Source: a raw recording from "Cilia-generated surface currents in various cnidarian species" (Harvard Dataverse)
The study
Live cnidarians of many groups (corals, anemones, corallimorpharians, zoanthids, octocorals, hydrozoans, jellyfishes and others) were filmed after fluorescent beads were applied, to trace any water movement along the body surface. There are usually three specimens or colonies per species; no treatments or controls are recorded.

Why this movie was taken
It is one recording of that survey, not chosen for what it shows. Millepora is a fire coral, a calcified hydrozoan colony with tiny polyps in pores. A concentrated suspension of 63-75 µm beads was applied; when is not recorded. Single magnified view, colour camera, red fluorescence lighting. Beads are bright dots or clumps, or discs when out of focus; glow enlarges them. Cilia are not labelled and no tissue stain is recorded; tints depend on lighting. The round black border is the edge of the optics. Orientation and scale are unknown. 300 frames, 0.1001 s apart, 9.0 to 38.9 s of a 39 s video (one frame in 3 kept, shrunk 4.50x, cropped). Beads can also move by sinking, leftover flow or animal movement, and can stick in mucus; whole-view shifts and focus or brightness changes can come from the camera or operator.

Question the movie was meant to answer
Do beads on or near the colony surface move, and if so where, in which direction and how consistently?

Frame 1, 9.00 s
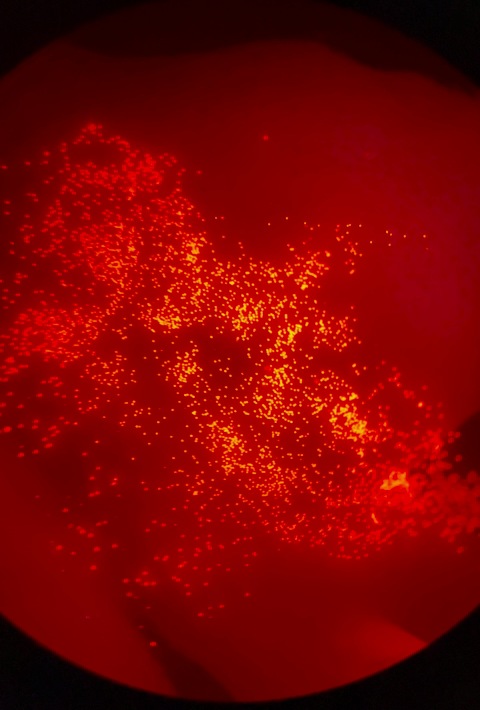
Millepora is a colony of tiny hydrozoan polyps sharing one calcareous skeleton under a thin living tissue, the coenosarc. In fire corals generally, mouth-bearing gastrozooids and stinging, mouthless dactylozooids extend from separate pores [PMC9254672], and a network of canals inside the tissue joins them; symbiotic algae add photosynthetic food to captured prey [PMC13740454]. In other colonial hydroids, muscular contraction of the polyps drives fluid through such internal canals [PMC4659590], perhaps helped by gastrodermal flagella, but whether the outer epidermis also drives water is a separate question, and the one tested here. Most stony corals have cilia over the tissue that carry particles and stir the water next to it [PMC7200650]; whether fire coral epidermis does the same cannot be assumed. Beads carried steadily along consistent paths close to the tissue would point to surface transport; beads that stay put would point to weak flow, or to adhesion in mucus.

At this moment the colony carries a dense but patchy load of beads, with single beads, tight clusters and nearly bare areas between them. Beads are sharp centrally and swell into discs toward the edges, so they lie at different depths, probably because the colony surface is curved, though some may still be suspended. I cannot identify extended polyps. The patchiness could reflect uneven application, settling into relief or mucus trapping, and one frame cannot show transport.

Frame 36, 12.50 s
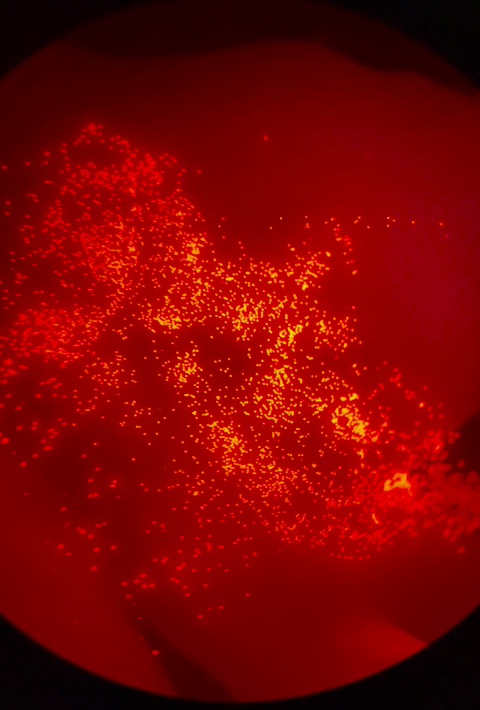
Most of the beads on this Millepora stay put over 3.5 s. The central clusters, the bare gaps and the isolated bead beyond the patch all keep their places, so the coenosarc shows no broad, fast surface transport. Settling on the surface or sticking in mucus would explain this, with flow there weak or absent.

The water close above does move. Beads beside the patch's upper edge climb into the sparse file and slow as they join it; its outer end creeps away from the patch at one to two bead widths per second, while beads at its inner end barely move or drift back the other way. Water therefore seems to converge on the file and part along it, which a single drifting mucus strand would not do. Other beads glide at up to two bead widths per second across the upper lobe, past fixed neighbours. A camera shift cannot explain such selective, divergent motion.

Two slower motions lie at the surface itself. Many beads at the opposite margin creep outward by about half a bead width, as if sliding down a slope or carried weakly. On the flank, beads edge toward a bright clump, and a dense cluster beside it widens the bare hole it already had. Contracting mucus or hidden polyps could gather beads this way; epidermal cilia remain possible but unseen.

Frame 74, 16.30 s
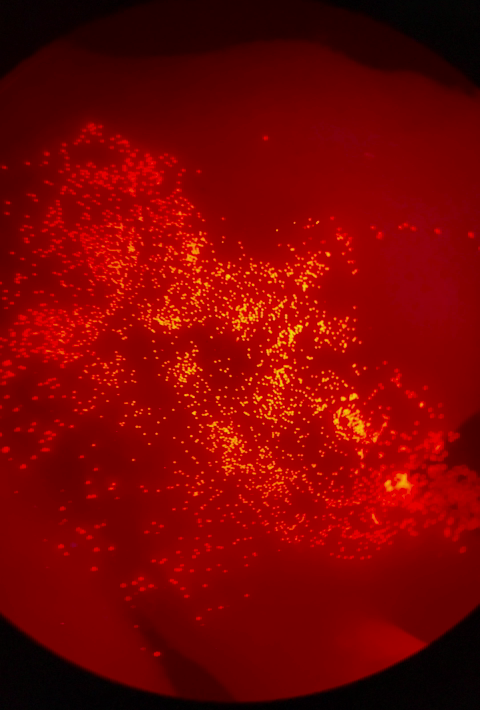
Water just beyond the patch's upper edge keeps carrying the outer part of the sparse file away, and it is speeding up: the beads go from about one bead width per second to about three over these 3.8 s, broadly keeping their order. At the inner end, beads instead swing back toward the patch. A jerk from a contracting polyp or one drifting mucus strand fits this poorly; a current that parts and strengthens along the path fits better.

The leading beads also blur as they accelerate, though nearby settled beads stay sharp, so they are changing depth. Rising or sinking could blur them alike, but gaining speed suggests that they leave slow water near the colony for faster water farther off. The case for epidermal cilia as the sole driver weakens without being excluded.

Motion is not confined to the edges. Beads still glide across the upper lobe; one slows almost to a stop among settled beads, as if landing, while others pass on. The coenosarc beneath the main patch shows no net transport, but beads keep edging toward the flank clump, whose side lobe pinches off, and a string of beads tightens beside the open loop. The beads at the far margin still creep outward at an unchanged rate.

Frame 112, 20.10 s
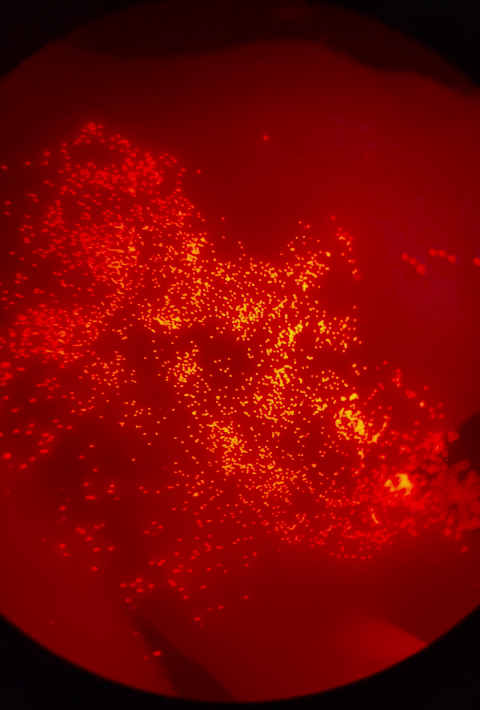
Water keeps carrying the sparse bead file away from the patch, but its path now slants back along the patch's flank rather than straight outward. The beads still gain speed, from about three to nearly five bead widths per second, with no jerk or reversal of the kind expected from a polyp contracting. The trailing beads swing further sideways than those ahead, so the file bends. Taut mucus alone would not do that; loose beads in a curving current fit better.

These beads blur further while settled beads nearby stay sharp. Blur and speed grow together, as they should if the beads are leaving slow water close to the colony for faster water beyond, which makes lifting likelier than sinking. Beads so far from the surface say little about ciliary beating at the epidermis.

Over the coenosarc, the central clusters and bare gaps still hold their places. On the upper lobe, another drifting bead slows to rest beside fixed neighbours while others glide on, so the colony is probably still collecting beads from the water. On the flank, gathering continues: the loop narrows, and beads beside it join into a thicker string. That looks like mucus drawing in, or polyps handling beads, though I see no polyp. Local ciliary flow too weak to dislodge settled beads remains possible.

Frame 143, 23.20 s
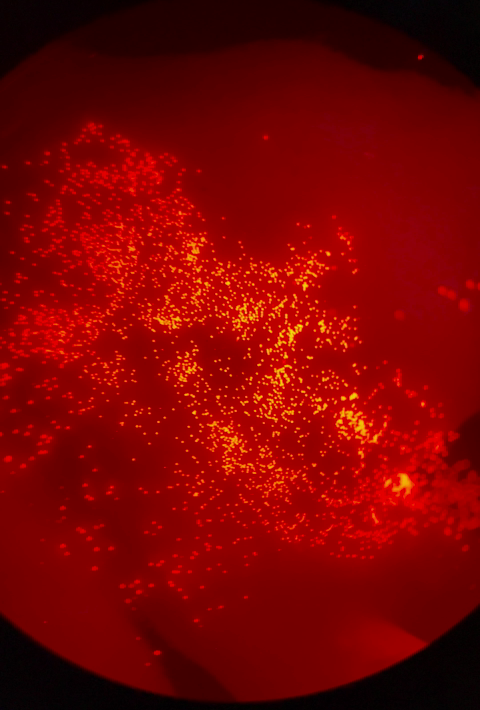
The water above the colony is drifting as a broad sheet rather than as a narrow stream. Besides the familiar file, a blurred lone bead now moves away from the patch's flank beside it, and another bead enters the view well beyond the patch. All three travel in nearly the same slanting direction, at roughly five to six bead widths per second. Matching motion across such separated beads fits bulk flow, and makes the narrow current or single mucus strand I proposed earlier less likely.

The lone bead began near the file's inner end as a sharp, almost stationary bead. It has since blurred and sped up while passing over the corner of the patch, where settled beads stay sharp. A bead seen out of focus over the colony must lie above it, so this one is rising away from the surface into faster water. Leftover flow from applying the beads, or convection, could lift it; ciliary driving is not excluded, but nothing ties this motion to the epidermis.

Beads on the coenosarc mostly hold their places beneath this drift, so they probably lie in slow near-surface water or adhere to mucus. On the flank, the loop's hole closes as its beads bunch together, and the outer margin beads still creep.

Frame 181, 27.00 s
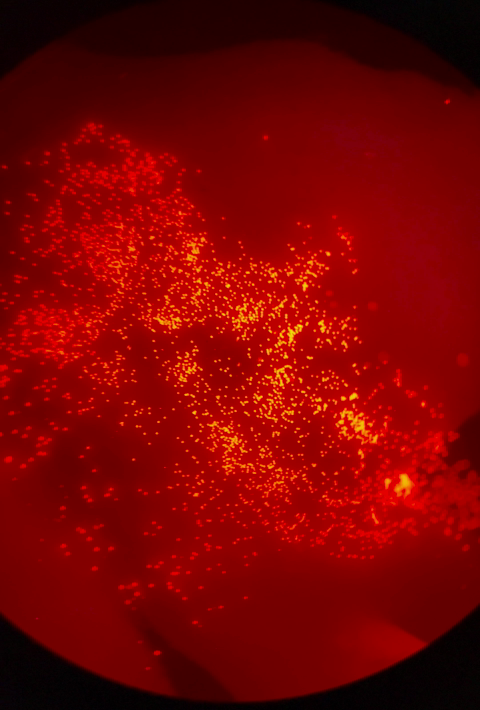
Water keeps drifting over the colony, and more suspended beads now reveal it. The old file leaves the view, while the lone bead continues at an almost constant pace of about six bead widths per second. Two or three more blurred beads slide out across the patch's flank, passing settled beads that remain sharp and in place. That crossing shows they travel in water above the coenosarc rather than being dragged along it, and several blur and quicken as they go, so they are still rising.

The drift is not uniform. The distant bead's path has turned steeper and is slower than the lone bead's, and the less blurred newcomers lag. A curving flow that is slow near the colony and faster above it would do this.

A rising current could come from warming, since illuminated corals heat the water at their surface [PMC3372474], or from leftover circulation; both seem likelier than cilia, whose beating acts close to the epidermis, but nothing here measures the cause. On the upper lobe two more drifting beads slow toward rest. The settled clusters and central bare gaps show no net transport, consistent with slow near-surface water or mucus adhesion. The flank clusters still tighten and margin beads still creep, both more slowly, and I see no polyp movement.

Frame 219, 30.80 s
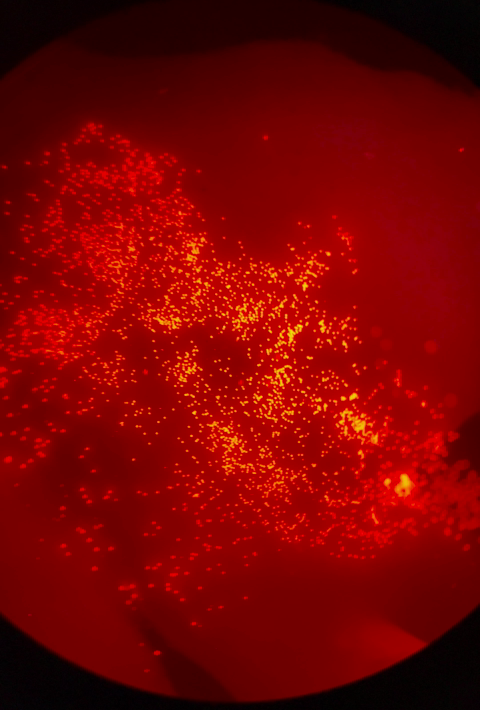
Water above the Millepora colony keeps flowing past the same flank, now carrying a second group of beads along much the same slant as the earlier lone bead, which leaves the view early on. Four strongly blurred beads advance without slowing; the pair nearest the patch lags but gains speed as it blurs further. This repeated path points to persistent bulk flow rather than one passing pulse. Beads crossing the same place beyond the flank are as fast as the lone bead was, so the flow has not visibly faded. That slightly favours convection or another sustained source over leftover stirring, though the test is short and beads may cross at different heights. The distant bead still follows its slower, steeper path, so the shear persists.

Dim beads also pass over the patch itself, at about a third to two-thirds of the leading flank beads' speed. One blurs and quickens over sharp, fixed neighbours, so water is lifting away from the coenosarc there too. Sharp clusters below, and the isolated bead beyond the patch, hold their places. Settled central beads therefore show no surface transport, but if mucus holds them, they would not reveal weak ciliary flow. On the far margin, beads still creep outward, so this surface is not wholly at rest.

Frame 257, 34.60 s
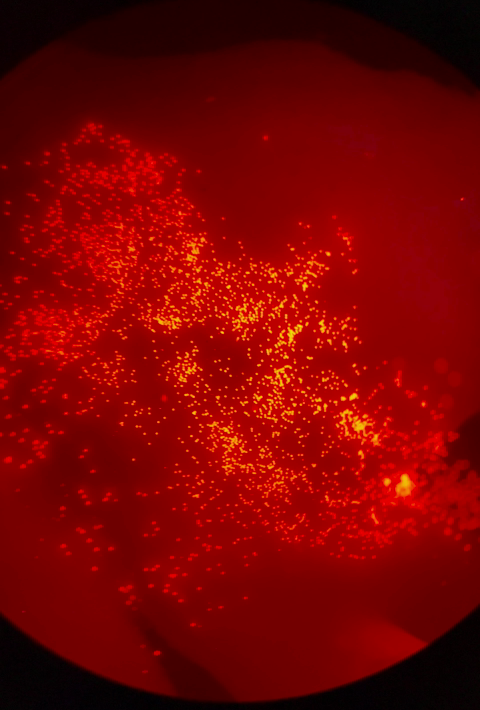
Water above the Millepora colony is still circulating, and it appears to turn as it moves. The blurred pair leaving the flank keeps an almost constant speed. The bead ahead of it travels slightly faster until it leaves the view, and at least one more dim bead follows behind.

Direction varies with place: a faint, elongated particle beyond the patch's upper edge moves mostly sideways, the flank beads slant, and the sharply focused distant bead heads nearly straight along the edge of the view at about two-thirds of the pair's speed. A broad curved circulation with shear would explain this, probably convection or another sustained source, although slow-fading stirring is not excluded.

The dim bead over the bare gap follows a steeper path than the flank beads, at under half the pair's speed, as expected if it lies in slower water nearer the coenosarc. The central settled beads beneath keep their arrangement, and I see no polyp contraction. On the flank, the bright clump's last small hole fills in, a late step in its slow gathering, and beads on the far margin still creep outward. Apart from these local motions, the colony surface shows no transport of its own, though mucus-held beads could hide weak ciliary flow.

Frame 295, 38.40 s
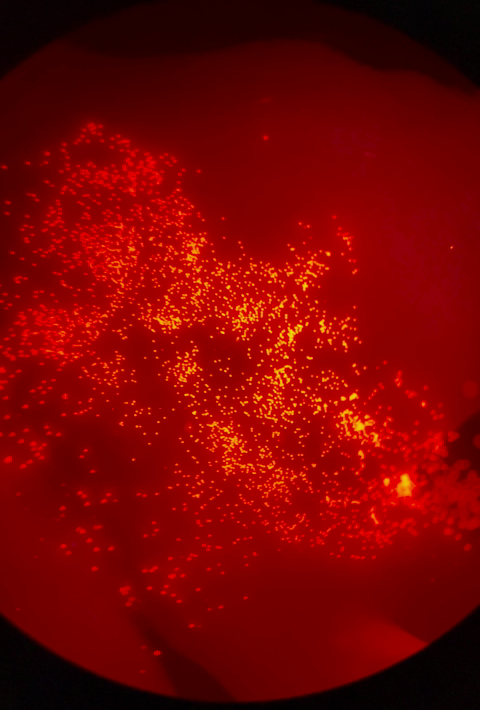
Water above the Millepora colony keeps its steady, curving circulation to the end of this interval, and different particles now trace more of the turn. The faint elongated particle moves sideways beyond the patch's upper edge, slightly faster than before. The distant bead advances without slowing, its path bending back toward the colony. On the flank, the blurred pair drifts out of view and a following bead takes the same slanting path at about the same speed. Beyond the opposite margin, a few faint particles move the other way, at under one bead width per second, as the slower side of a broad gyre would. In stony corals, ciliary vortices measured 0.2-0.5 mm across [PMC7200650], only a few bead diameters; this circulation spans the whole view, a scale that makes convection, or stirring that fades too slowly to detect here, likelier than cilia.

The dim bead within the patch continues past fixed neighbours at about half the flank beads' speed, again fitting slower water near the coenosarc. Central settled beads show no net transport, and no polyp visibly moves; some beads at the far margin still creep outward. The recording shows water moving over the colony but no flow attributable to its epidermis, and adhesion in mucus could hide weak flow.

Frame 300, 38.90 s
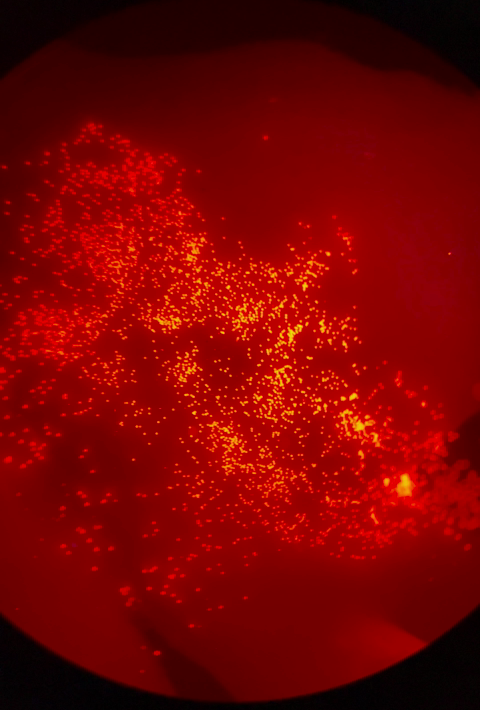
The water above the Millepora colony keeps drifting in this last half second, while the beads settled on the coenosarc do not move detectably. The faint elongated particle beyond the patch's upper edge slides a little further sideways, and the distant bead advances a similar small distance along a path still leaning toward the colony. These two differing directions again fit a curved flow, but half a second is too short to test whether it is fading.

The dense clusters, including those toward the flank, keep their shape and spacing, and I see no polyp contraction. Over the whole recording, the freely drifting beads are best explained by bulk water, probably convection or lingering stirring, rather than by beating epidermal cilia. The slow creep at the far margin and the gathering of beads on the flank are different: they happen at the surface itself, and sliding, mucus or hidden polyps could cause them. Weak ciliary flow remains untested wherever mucus or weight holds beads in place; separating it from the background drift would need small loose particles very close to the epidermis and a bead-only control.

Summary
Millepora is a colony of tiny polyps joined by thin coenosarc over a calcareous skeleton. Its internal canals are not visible here. Throughout 9.0-38.9 s, most beads on the coenosarc held their places and central bare gaps stayed open, probably because beads had settled in slow near-surface water or stuck in mucus. Exceptions were local: beads on one flank gathered into clumps and strings, fastest before about 27 s, and beads at the opposite margin crept outward throughout, more slowly later.

The water above did move. Beads near the patch's upper edge converged into a file, parted along it, then blurred and sped up from about one to five or six bead widths per second by 23-27 s. Other beads crossed the patch and flank until the end, blurring over sharp, fixed beads, so they were rising into faster water. Several beads drifting over the upper lobe instead slowed to rest among settled ones, at about 16-28 s. A distant bead kept an almost constant speed from 27.0 to 38.9 s while curving back toward the colony. These paths suggest a broad circulation with lift near the colony, driven by convection, leftover stirring or another unseen source. I could identify no polyps.

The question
Partly answered. Beads on the colony surface mostly do not move: central beads keep their positions to well under a bead width. Two surface areas do move: the margin beads, outward at up to one bead width in seven seconds, and the flank beads, toward a clump. Neither is a broad, uniform stream. Beads above or beside the surface drift smoothly, in directions that differ by place and height but repeat from bead to bead along the flank. Blurred beads passing sharp, fixed ones place much of this flow above the coenosarc. In colony #1 of the same species most settled beads also held still, with slow creep on one flank, while suspended beads drifted past. The movie cannot exclude weak ciliary flow beneath heavy or mucus-bound beads, nor identify what drives the bulk water.

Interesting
First, the flank gathers beads. A cluster with a bare hole from the start opens a little, then closes by about 27 s as its beads join into strings; its neighbour pulls from an arch into a clump whose last hole fills by about 35 s, while beads around it move inward. Contracting mucus, or hidden polyps handling beads, could do this; fire coral polyps do reach out and pass prey to one another [PMC9254672]. The change is clear, its cause very uncertain. Close-up imaging with mucus staining, before and after muscle relaxation, would help.

Second, beads lift off near the upper edge while others come to rest on the neighbouring lobe. Near-surface beads beside the edge first move opposite to the drift they later join higher up. I am fairly sure of the rise where beads blur over sharp ones. Heating by the lamp is one candidate, since illuminated corals warm at their surface [PMC3372474]; a side view, with lamp dimmed and with a bare skeleton, would test it.

Third, separate particles turn in the same sense around the patch, including a few on its far side moving opposite to the file at under one bead width per second. The colony may sit within one gyre. I am moderately confident; mapping flow with and without a colony would separate this from surface-driven flow. The margin beads' outward creep could belong to it, or be sliding down a slope.

